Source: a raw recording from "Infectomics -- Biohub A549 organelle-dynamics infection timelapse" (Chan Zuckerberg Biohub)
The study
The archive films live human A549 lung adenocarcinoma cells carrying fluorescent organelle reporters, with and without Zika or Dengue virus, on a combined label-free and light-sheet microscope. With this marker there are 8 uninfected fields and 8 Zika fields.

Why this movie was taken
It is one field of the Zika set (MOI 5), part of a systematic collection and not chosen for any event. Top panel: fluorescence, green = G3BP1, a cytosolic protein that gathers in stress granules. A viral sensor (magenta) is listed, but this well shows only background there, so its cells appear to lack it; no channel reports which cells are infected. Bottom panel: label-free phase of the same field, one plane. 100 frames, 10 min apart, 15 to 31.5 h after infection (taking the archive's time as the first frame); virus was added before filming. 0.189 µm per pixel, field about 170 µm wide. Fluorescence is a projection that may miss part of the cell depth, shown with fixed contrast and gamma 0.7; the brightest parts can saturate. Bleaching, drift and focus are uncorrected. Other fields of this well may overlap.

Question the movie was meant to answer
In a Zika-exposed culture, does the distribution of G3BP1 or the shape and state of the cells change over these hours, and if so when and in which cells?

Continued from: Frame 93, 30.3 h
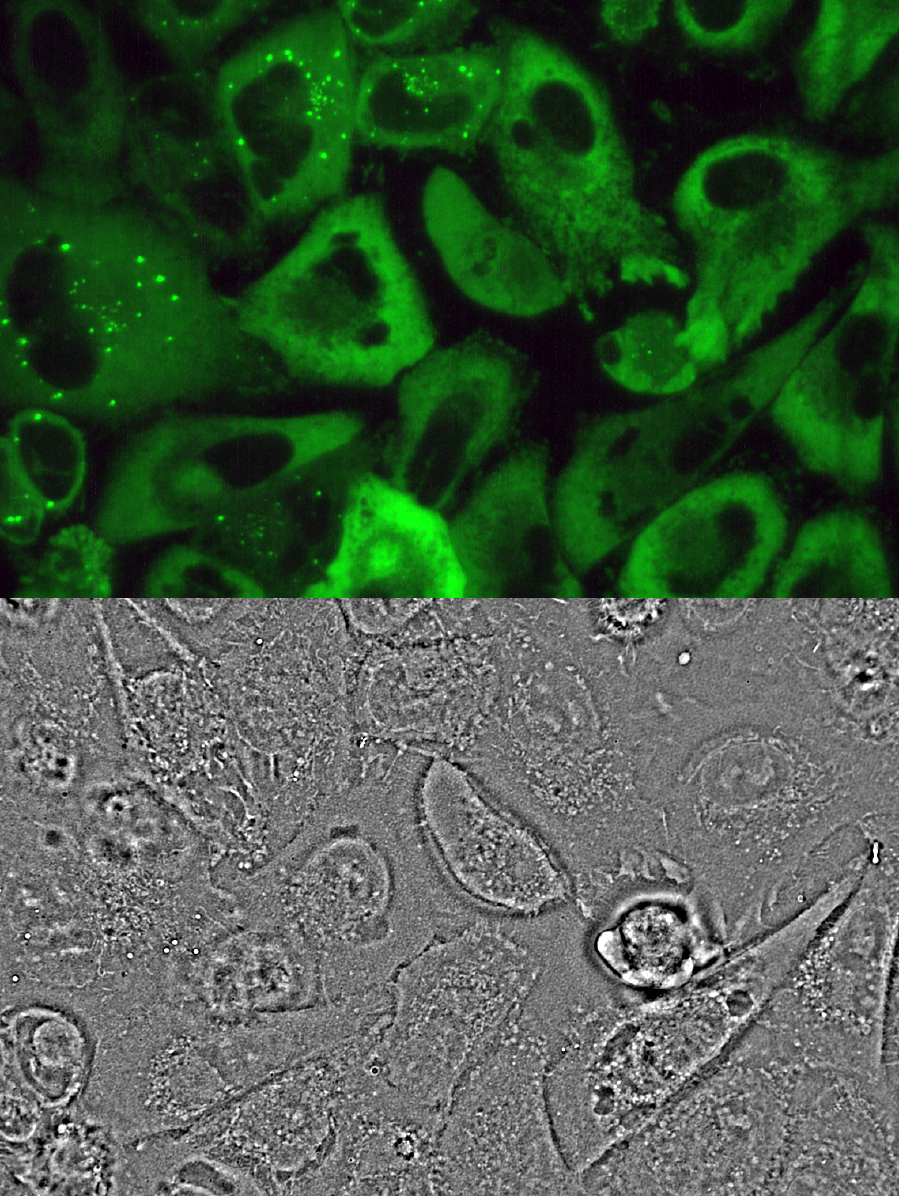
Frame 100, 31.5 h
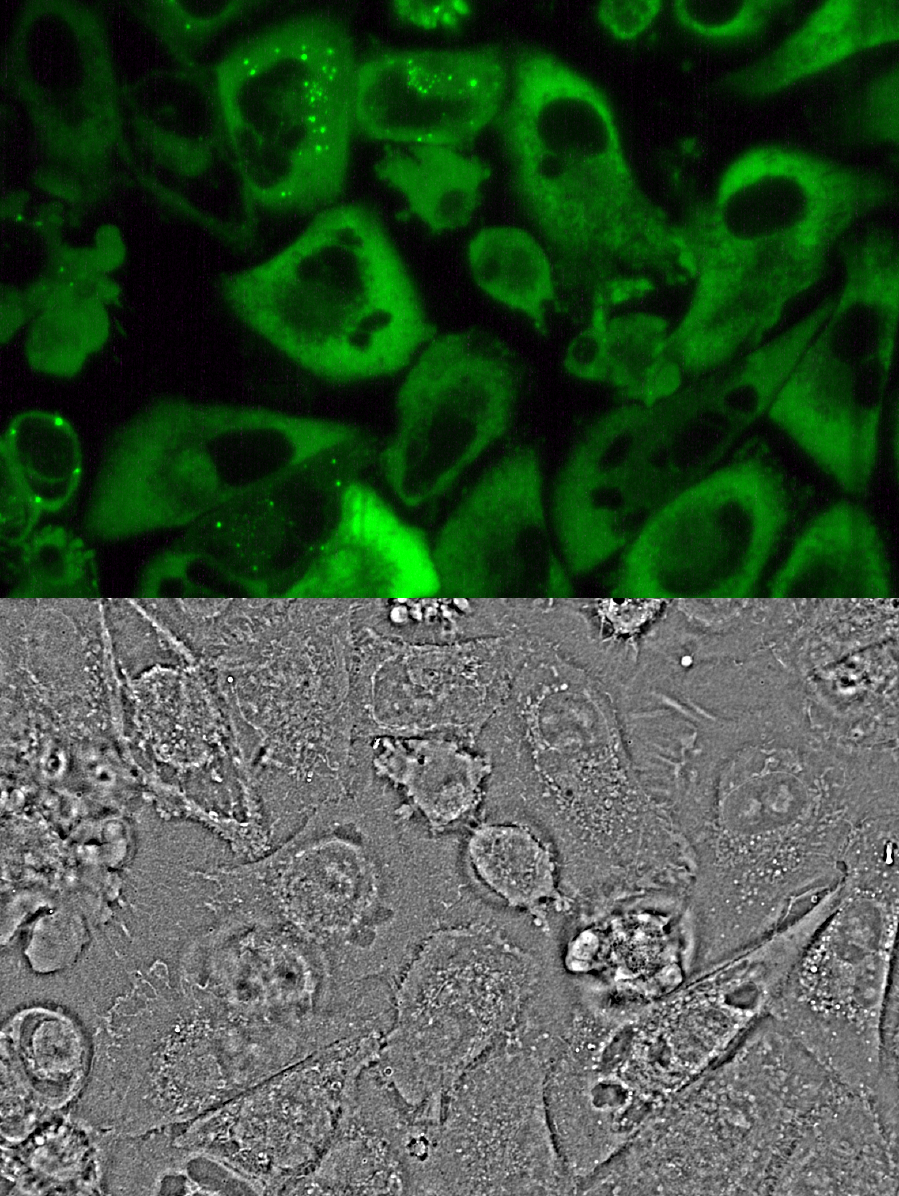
The granular cell at the field edge dies in its stress-granule state. Still spread at 31.3 h, with condensates around two nuclear profiles, within ten minutes it contracts into a large blebbing mass, stripping the substrate bare. Its blebs keep smooth G3BP1 and few puncta remain, as in the binucleate cell, which suggests apoptotic contraction with the membrane still largely sealed. The granular upper sister of the fourth cell also collapses into bright blebs by about 31.2 h. Most deaths I could follow thus came from cells that had shown granules, yet the third and fourth cells, the dim cell below the vacuolated one, and the small vacuolated edge cell survive with theirs, so condensation may mark lasting stress without causing death.

The contracted former bright-pair cell was indeed in mitosis: it constricts by 31.2 h, separates by 31.3 h, and its granule-free daughters begin respreading, the upper one excluding G3BP1 from a re-forming nucleus.

The vacuolated cells remain intact. G3BP1 responses, division and death therefore stay unsynchronised to the end, and nothing here shows which cells Zika infected.

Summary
G3BP1 stays dissolved in the cytosol until translation stalls; released mRNA then drives it into stress granules. Here each cell switched on its own schedule. The binucleate cell was granular by 15.2 h, cleared by about 17 h, condensed again at 23.8 h, and died soon after 26.7 h without visibly resolving that second stall. The large dim cell became granular at 15.3 h and the field-edge cell at 15.8 h; they died near 24 h and at 31.5 h. Later responders were the third cell (20.8 h), the fourth (21.8 h), a small vacuolated edge cell (22.7 h), the fourth's sister (23.3 h), and several more, weakly or late, from 24.8 to 29.2 h. Others kept G3BP1 dispersed, and several divided without visible granules, though one division may have failed. Deaths began near 24 h; nearly all those I could follow struck cells that had shown granules, including the spindle cell (26.2 h). Surviving cells spread into the gaps, and several cells probably formed vacuoles, from 20.8 h on. PKR sensing viral RNA is a plausible trigger, but nothing here demonstrated it.

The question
The movie answers partly. G3BP1 distribution does change, in about a dozen cells and without synchrony: the binucleate cell (15.2 to 16.5, then 23.8 to 26.7 h), the large dim and field-edge cells at the left (from 15.3 and 15.8 h), the third and fourth cells (20.8 and 21.8 to 31.5 h), and later others. Cell state also changes, through division, vacuolation (20.8 h on) and, from 23.8 h, death. Most deaths followed granules, but numbers are small; one vacuolated edge cell died without clear granules. The 15.0 h frame is too blurred to exclude granules, so the first onset is unknown. In two uninfected fields of this set, sampled over the same hours, I saw no granule-filled cells and no large vacuoles, whereas division and indented or paired nuclei were common. The contrast favours an effect of virus exposure, but those fields come from one well, and without an infection marker no single response can be assigned to Zika.

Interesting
The binucleate cell ran two granule cycles about seven hours apart and died in the second. Recovery through GADD34 may work once and then fail. The cycles are clear; the mechanism is a guess from one cell. Track many cells with a translation reporter, with PKR or GADD34 knocked out, then stain for viral antigen.

In the third, fourth and small edge cells, G3BP1 gathered in a mass beside the nucleus before granules appeared across the cytoplasm, up to three hours earlier in the fourth. Condensation may start at a specialised site, perhaps near viral ER factories. But a cell below the spindle cell kept a similar mass for about ten hours without granules, so the mass does not by itself predict them. Image G3BP1 with ER and double-stranded RNA markers in infected and uninfected cells.

Vacuoles and granules can share a cell. The small edge cell and the third cell's dim neighbour vacuolated first and became granular about two hours later, while the bright left cell and the lower-right cell kept vacuoles without granules. Vacuolation might be an earlier stage of ER stress in infected cells; confidence is low, from two cells. Score both features over time against Zika envelope staining and an ER marker.

